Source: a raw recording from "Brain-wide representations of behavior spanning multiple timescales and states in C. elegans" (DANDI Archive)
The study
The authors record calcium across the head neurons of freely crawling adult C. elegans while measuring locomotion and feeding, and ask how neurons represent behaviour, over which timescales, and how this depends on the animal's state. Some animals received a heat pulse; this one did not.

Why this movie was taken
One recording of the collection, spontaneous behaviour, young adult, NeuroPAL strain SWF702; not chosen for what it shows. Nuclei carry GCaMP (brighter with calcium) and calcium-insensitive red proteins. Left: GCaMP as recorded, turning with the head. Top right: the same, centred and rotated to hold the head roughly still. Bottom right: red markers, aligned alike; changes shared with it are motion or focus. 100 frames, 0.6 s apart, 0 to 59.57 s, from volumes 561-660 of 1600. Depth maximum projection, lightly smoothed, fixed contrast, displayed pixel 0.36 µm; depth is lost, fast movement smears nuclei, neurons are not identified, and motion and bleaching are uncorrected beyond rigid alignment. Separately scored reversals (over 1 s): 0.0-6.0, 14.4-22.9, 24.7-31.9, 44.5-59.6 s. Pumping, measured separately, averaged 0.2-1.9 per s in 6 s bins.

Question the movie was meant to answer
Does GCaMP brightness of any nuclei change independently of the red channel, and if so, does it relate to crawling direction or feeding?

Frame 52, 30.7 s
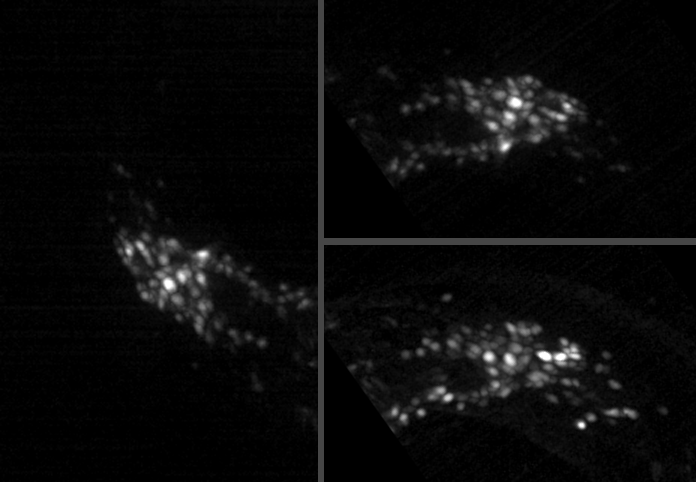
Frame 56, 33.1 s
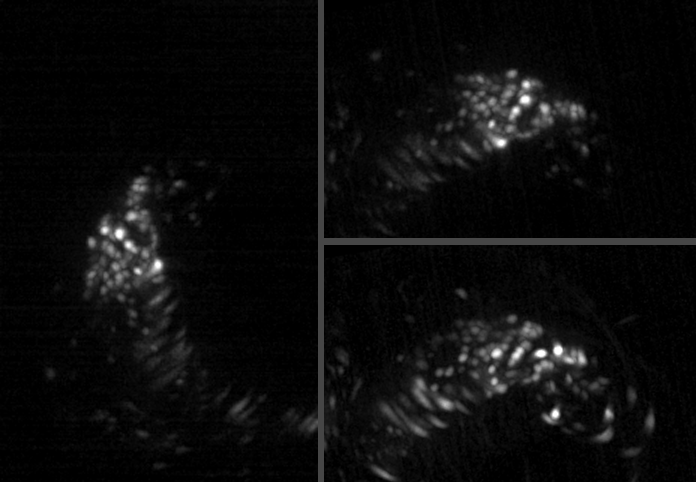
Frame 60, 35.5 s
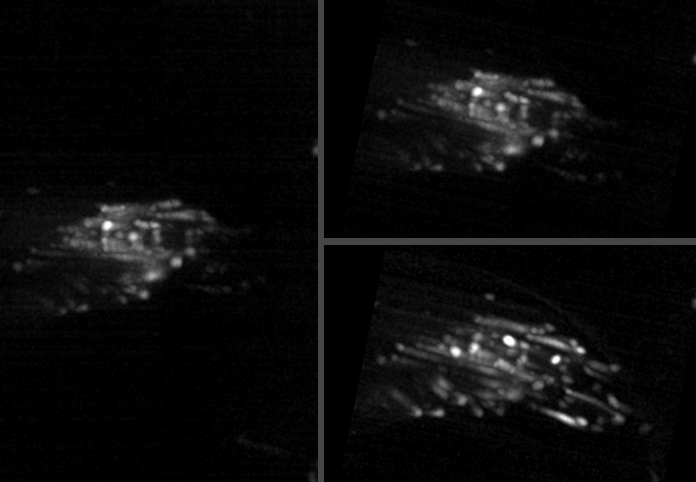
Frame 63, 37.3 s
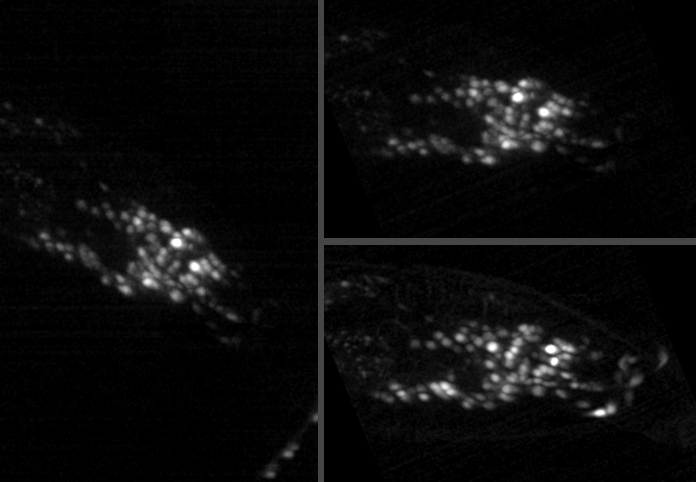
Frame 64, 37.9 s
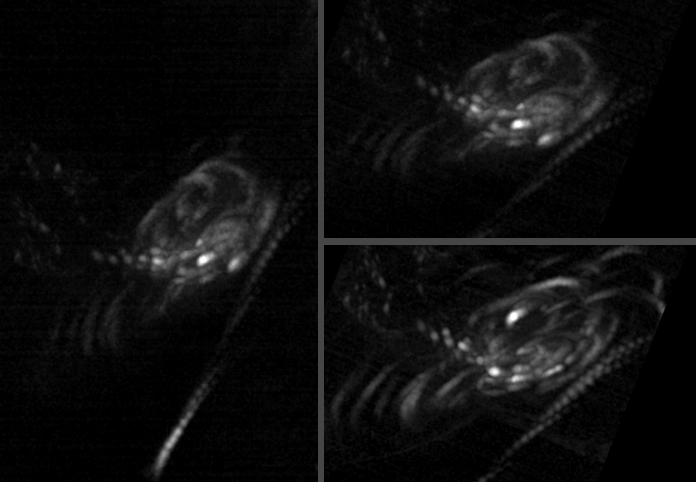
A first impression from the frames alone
One low-red nucleus rises in GCaMP during the omega-like ventral turn, starting after the fold has begun. The frames show this nucleus emerging from about 33.7 s, roughly 1.8 s after the reversal ends, and becoming one of the two brightest by 37.3 s while its red stays dim. The head is already folding by 31.9-33.1 s, so the GCaMP rise trails the start of the bend and peaks near its limit. Turn neurons such as RIV and SMDV are known to be active in ventral turns. The lag could be slow nuclear calcium in a cell that drives the turn, or a cell that monitors or ends the bend. I infer a calcium rise because overlap with a bright red neighbour is not evident. There is only one deep turn, and identity is unknown.

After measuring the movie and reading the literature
A known-type head-bend signal, strongest in one turn
A neuron that seemed to switch on in one deep turn also brightened, about a second late, at all five marked head bends toward the presumed belly side in that worm, most strongly in the turn; in a second worm this held only after its first reversal, and known head-steering neurons do much the same.

Three needed tests cannot be run here: 3D tracking, cell identity, and more than one deep turn. The second worm supports the reading only in part.

The rise itself is real. One dim-red nucleus goes from about 265 to at least 565 units of GCaMP between 31 and 37 s, while its red stays near 130 until the last frame. The peak touches the display ceiling. It starts after the fold, but is brightest as the head begins to unbend.

The account of a cell that emerges in the turn does not hold. The nucleus is visible in most frames, and its GCaMP rises in 5 of 5 bend episodes toward the chain side, presumed ventral, falling back after 4 of 4 that end within the clip. Brightness follows bend at 0.63 with about 1 s lag; no shifted control of 81 reaches that, and the correlation without the deep turn is 0.54. The cell's red also correlates with bend, 0.33, so depth projection contributes something, but the relation survives removing red (0.50-0.57). The turn is larger in size: its 5 frames at matched bend all exceed the other 12. That is a single event.

In rec_16049366, a nucleus in the same place rises in the 4 complete bend episodes from 31 to 56 s, with best-lag correlation 0.69 in that reversal. Over the whole clip there is no significant coupling (0.19), from frame 34 it is suggestive only (0.48, 9% of shifts as high), and the first two episodes show little rise. These windows were chosen after seeing the trace. Its level roughly doubles from the first reversal on, so state matters as well as posture. In rec_16049374 a similarly placed nucleus rises across a reversal; bend was not measured. The other three movies gave no counterpart.

The ordinary explanation is a head-steering neuron. RMEV rises with ventral bends; SMDV does so in forward crawling, in step with RMEV; SMDV, RMDV and RIV are higher in ventral turns, and SAA oscillations grow in reversals. A place in front of the ring hints at RMEV, but that is inference. Seen: calcium that follows bending in one worm, and in part of a second. Untested: identity, whether it drives, monitors or ends the bend, and whether the extra turn signal recurs. A slow nuclear indicator alone could give the lag. The source paper could not be opened. What may be new is only how state scales the bend signal, and two worms do not settle that.

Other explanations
1. A turn-only cell. Against: it rises in 5 of 5 bend episodes, 4 of them not this turn. About 5%. Extra gain in the turn remains (5 frames 378-556 against 12 at 225-377), but n is one turn.
2. Overlap, depth or focus. For: depth projection, crowded field, candidate red correlates 0.33 with bend and reaches 172 in the last frame; 33.1 s cannot be separated. Against: red up about 10-30% against GCaMP about doubled, bend correlation survives removing red, flat global G/R. As the main cause, about 12%.
3. Two nuclei joined in tracking. For: 33.1 and 37.9 s unusable, 34.3-35.5 s smeared, alignment jumps about 40 px at 35.5 s. Against: same place by the red pair in each clear frame. About 8%.
4. A state signal rather than bend. For: bent frames are brighter in forward (median 378, n=11, mostly this turn) than reverse (260, n=34); rec_16049366 rises from its first reversal. Against: straight forward frames are low (187, n=22), bends within reversals raise it. About 10% alone.
5. A monitor or terminator of the bend versus a driver: untested; a slow nuclear indicator gives the same lag.

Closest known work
Nearest: PMC4854516 (Shen et al. 2016; opened, passages): RMEV calcium rises in ventral head bends. Same: a bend-following cell in a compatible place. Differs: identified cells; its behaviour analysis excluded frames with reversals or turns. Left as possibly new: bend-following inside reversals and a deep turn, only if this is RMEV.
PMC13246447 (Kramer et al. 2026; opened, passages): SMDV, RMDV and RIV higher in ventral turns, SMDV and RIV higher in larger ones; SAA oscillations scale up in reversals. If the cell is one of these, little is left as new. Differs: identified cells, hundreds of turns.
PMC7014571 (Kaplan et al. 2020; opened, passages): SMDV peaks in ventral bends in forward crawling and oscillates with RMEV; SMD signals are altered in reversals.
PMC10617738 and PMC6010301: abstracts only, leads for a bend-monitoring role.

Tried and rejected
- Silent before the turn: rejected, seen in most frames.
- Dominant nucleus as brightness reference: near the display ceiling in many frames.
- First bend proxy (single brightest nose nucleus) jumped between objects; replaced by the centroid of anterior red nuclei, which still fails in some blurred frames (22.3, 37.9 s).
- G/R as main trace: noisy with such low red.
- Frames 6, 7, 56, 64, 70, 72, 75, 76, 91, 92 excluded as missing or mistracked.
- Whole-clip bend coupling in rec_16049366: failed (0.19, 13% of shifts as high), and from frame 34 still short of significance (0.48, 9%).
- A repeat in rec_16049392, rec_16049372 and rec_16049389: no counterpart picked out.

